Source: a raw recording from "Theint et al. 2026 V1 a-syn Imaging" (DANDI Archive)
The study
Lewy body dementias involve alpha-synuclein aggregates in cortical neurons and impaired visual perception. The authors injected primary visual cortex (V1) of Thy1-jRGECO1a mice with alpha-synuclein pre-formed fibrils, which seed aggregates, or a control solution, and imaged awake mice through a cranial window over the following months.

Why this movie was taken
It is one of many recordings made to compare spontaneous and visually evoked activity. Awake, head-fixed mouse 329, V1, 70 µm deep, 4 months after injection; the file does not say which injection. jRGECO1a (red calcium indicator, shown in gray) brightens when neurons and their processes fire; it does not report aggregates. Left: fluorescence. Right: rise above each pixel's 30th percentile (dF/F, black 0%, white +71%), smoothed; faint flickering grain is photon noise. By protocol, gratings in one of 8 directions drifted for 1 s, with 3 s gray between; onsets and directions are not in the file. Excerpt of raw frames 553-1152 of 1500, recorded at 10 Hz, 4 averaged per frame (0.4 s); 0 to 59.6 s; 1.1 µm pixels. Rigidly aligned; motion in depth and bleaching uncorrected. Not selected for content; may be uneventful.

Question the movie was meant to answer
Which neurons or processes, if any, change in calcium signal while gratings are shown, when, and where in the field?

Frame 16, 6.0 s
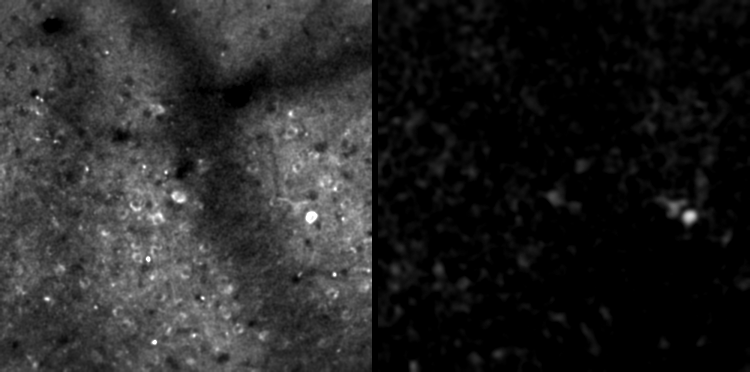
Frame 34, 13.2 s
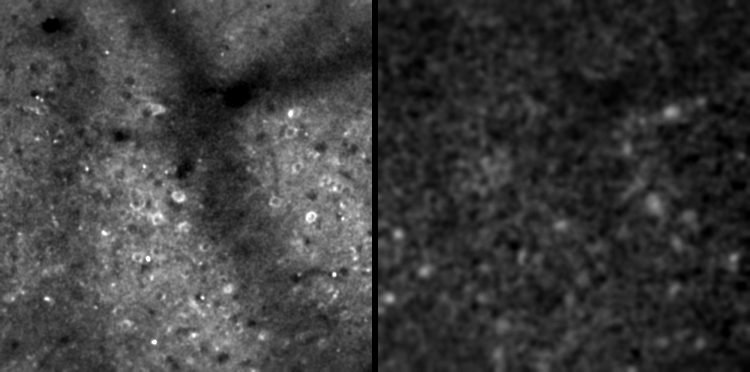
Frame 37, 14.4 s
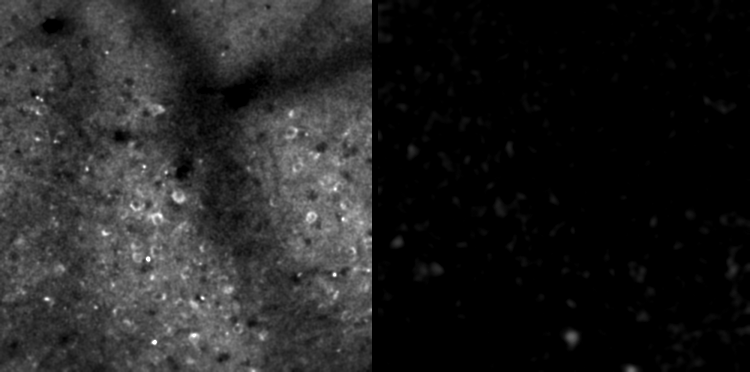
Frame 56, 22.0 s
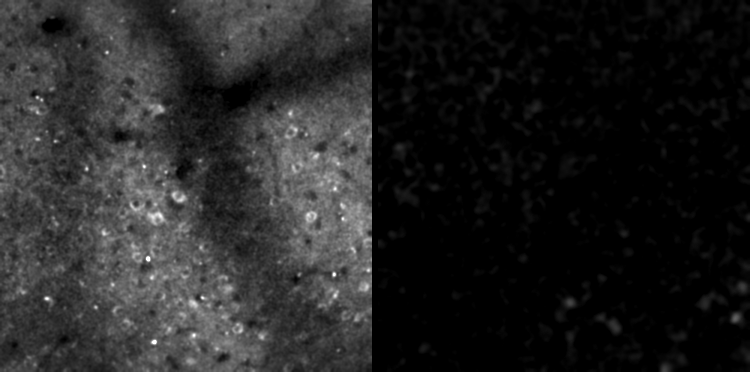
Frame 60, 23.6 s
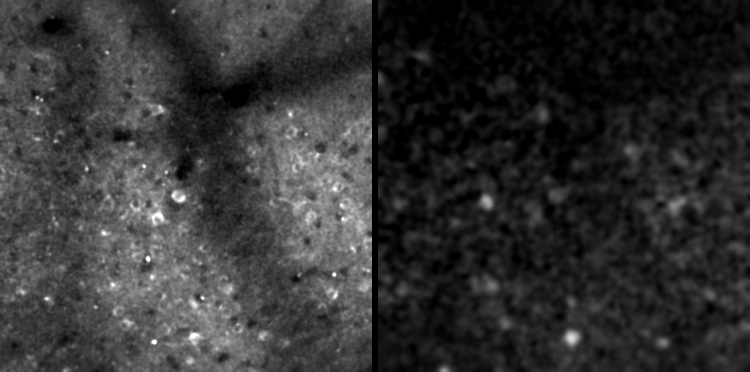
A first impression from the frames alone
A branched process flashes repeatedly, even in near-silent cortex, and independently of the neighbouring soma. Seen: the same Y-shaped profile is raised at 6.0, 15.2, 42.4, 50.8 and 56.0 s, and an elongated rise lies there at 23.6 s. The notes mention only the events near 6.0-7.2 and 55.2-56.0 s. At 15.2 and 50.8 s it is among the very few signals in an almost dark field. At 15.2 and 50.8 s the ring-shaped soma next to it shows no matching strong rise. Counting frame times from the excerpt start, these events lie in the later part of each 4 s period or at its end, whereas the notes place the neuropil peak at 0.8-1.6 s. Inference: this may be the branch point of an apical dendrite from a deeper neuron, with back-propagated spikes or a local dendritic event, active outside the main diffuse response. A small, dim soma with two processes would look similar. The process is easier to see when the neuropil is low, which biases the apparent timing.

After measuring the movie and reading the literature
A Y-shaped dendrite that flashes nine times
In one recording from an awake mouse's visual cortex, a single Y-shaped nerve-cell process lit up as one unit nine times in a minute, probably because it is the top of an ordinary neuron whose cell body lies just out of focus, although that cell body was not seen.

Two tests that would settle the identity of this structure, a z-stack and simultaneous imaging of its soma, cannot be run here, and grating onsets are not recorded. What follows concerns one process in one 60 s excerpt.

Right of the vessel shadow lies a small Y, barely visible at rest. In the fluorescence panel, against a local ring, it has nine peaks of 19-37% dF/F, all surviving regression on neuropil. None of 2717 displaced copies of the mask reached nine. Motion and focus do not explain it. Limbs, node and stem rise in all nine events, and averaging shows a thin branch that correlates at 0.53 against at most 0.17 for shams. Three times listed by the first reader are decay frames.

Two of the reader's emphases fail or weaken. Quiet cortex is not preferred: five of nine peaks fall below the median whole-field signal. Independence from the neighbouring soma is partial. Each fires without the other, so the Y is not leaked light. But zero-lag correlation is 0.285, the soma is high at five of nine peaks, and with the soma leading by 1.2-1.6 s the correlation is 0.40, beyond all 127 shifts. Shared stimulus timing could do this; I did not test that.

The Y also co-fires with a soma 244 px away in four of nine events, r 0.56 against a best-of-95 null maximum of 0.41. Common visual drive is the plain inference.

Timing is unresolved. All nine peaks fall 2.0-3.6 s into nominal 4 s cycles (p 0.018, post hoc), and only one of 28 active regions shares that clustering and phase. Against this, 7% of other periods do as well, and Y power does not peak at 4 s although field and soma do.

What is it? Two clear somata in the same plane carry similar limbs and flash five and six times; events with processes occur in three of four other movies. The Y's node is somewhat smaller than a soma, tapers, and has no dark nucleus. The simplest reading is the top of another superficial pyramidal cell cut by the plane. Against it, its soma is unseen, and it has more peaks than any of 95 other regions. Almost all L2, L3 and L5 pyramidal cells bifurcate near the L1/2 border, so a deeper parent is a serious rival.

The nearest known work finds nearly all L5 tuft events shared with the soma in V1. Nothing of principle is left as new. The source paper could not be opened.

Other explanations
1. Apical bifurcation of a deeper L3/L5 cell, lit by back-propagated or tuft-wide events: about 18%. For: bifurcations occur at this border, L5 is labelled. Against: node broad for a branch point; horned somata in plane offer a simpler match.
2. Process of the neighbouring ring soma, or its light: about 5%. For: r 0.285 at zero lag and 0.40 with the soma leading 1.2-1.6 s; stem r 0.32 against 0.19 in the far limb. Against: dissociation both ways; a lag above 1 s fits shared stimulus timing better than one membrane; 3 of 94 other ROIs reach 0.40 with that soma under the same lag scan.
3. Local dendritic event independent of its own soma: about 5%. Neither supported nor excluded.
4. Motion, focus, noise or processing: under 2%. Residual shift at most 0.3 px, focus similarity percentiles 31-87 at peaks, 0 of 2717 displaced masks.
Separate timing question, late or grating-off drive: perhaps 15%. For: p 0.018; only 1 of 28 ROIs with at least 5 peaks shares both R >= 0.63 and a mean phase of 2.0-3.6 s; the distant partner has 6 of 7 peaks at that phase. Against: no stimulus clock, post hoc, 7% of other periods do as well, 16% of periods carry more Y power than 4 s while field and soma peak at 4.05 and 3.95 s; inserted events of 0.12-0.16 are detected unevenly across phases.

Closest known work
Nearest: PMC6974354 (opened): in awake mouse V1, L5 apical tuft calcium events are widespread, about 3% branch-specific, and almost all tuft events also appear in the soma. Same: whole-branch events in V1 dendrites during gratings. Differs: parent cell known, both compartments imaged, GCaMP6. Left as new here: nothing of principle, only one example in one movie.
PMC7297530 (opened): EM of main apical bifurcations at the L1/2 border, including oblique L2 marginal cells. Same: the anatomy proposed. Differs: no activity.
PMC10192216 (opened): records L2/3 distal apical dendrites at 50-75 um in mouse visual cortex. Same depth and structure; differs in indicator and targeting.
PMC6181368 (opened): Thy1-jRGECO1a lines, pyramidal labelling and grating responses in V1 somata. Differs: no dendrites in the passages read.
PMC8643497 (opened): fibril-seeded mice, awake calcium imaging of L2/3 in somatosensory cortex; no dendritic calcium signals in the passages read.

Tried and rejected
Motion, focus, noise: rejected. Leakage from the neighbouring soma: rejected by double dissociation. Full independence from that soma: rejected, lagged r 0.40. Preference for silent cortex: rejected, 5 of 9 below median. Locking to 4 s: left open. Branch-only events: single-event values 0.02-0.07 against MAD 0.024, too noisy. 15.2, 50.8, 56.0 s as separate events: decay frames. The last part of a check stopped with an error, so the other two mice's fields were not template-matched; this matters little, as they are different animals.
Could processing have made it? The right panel's per-pixel baseline and 2.8 px smoothing blur the Y and make it look most striking in dark frames, so measurements used the fluorescence panel. Averaging 4 raw frames limits timing to 0.4 s and hides order within the Y. The 60 s excerpt (600 of 1500 raw frames) limits the counts. One optical plane turns an oblique tree or soma cap into a Y; that is the likely reason for its shape.

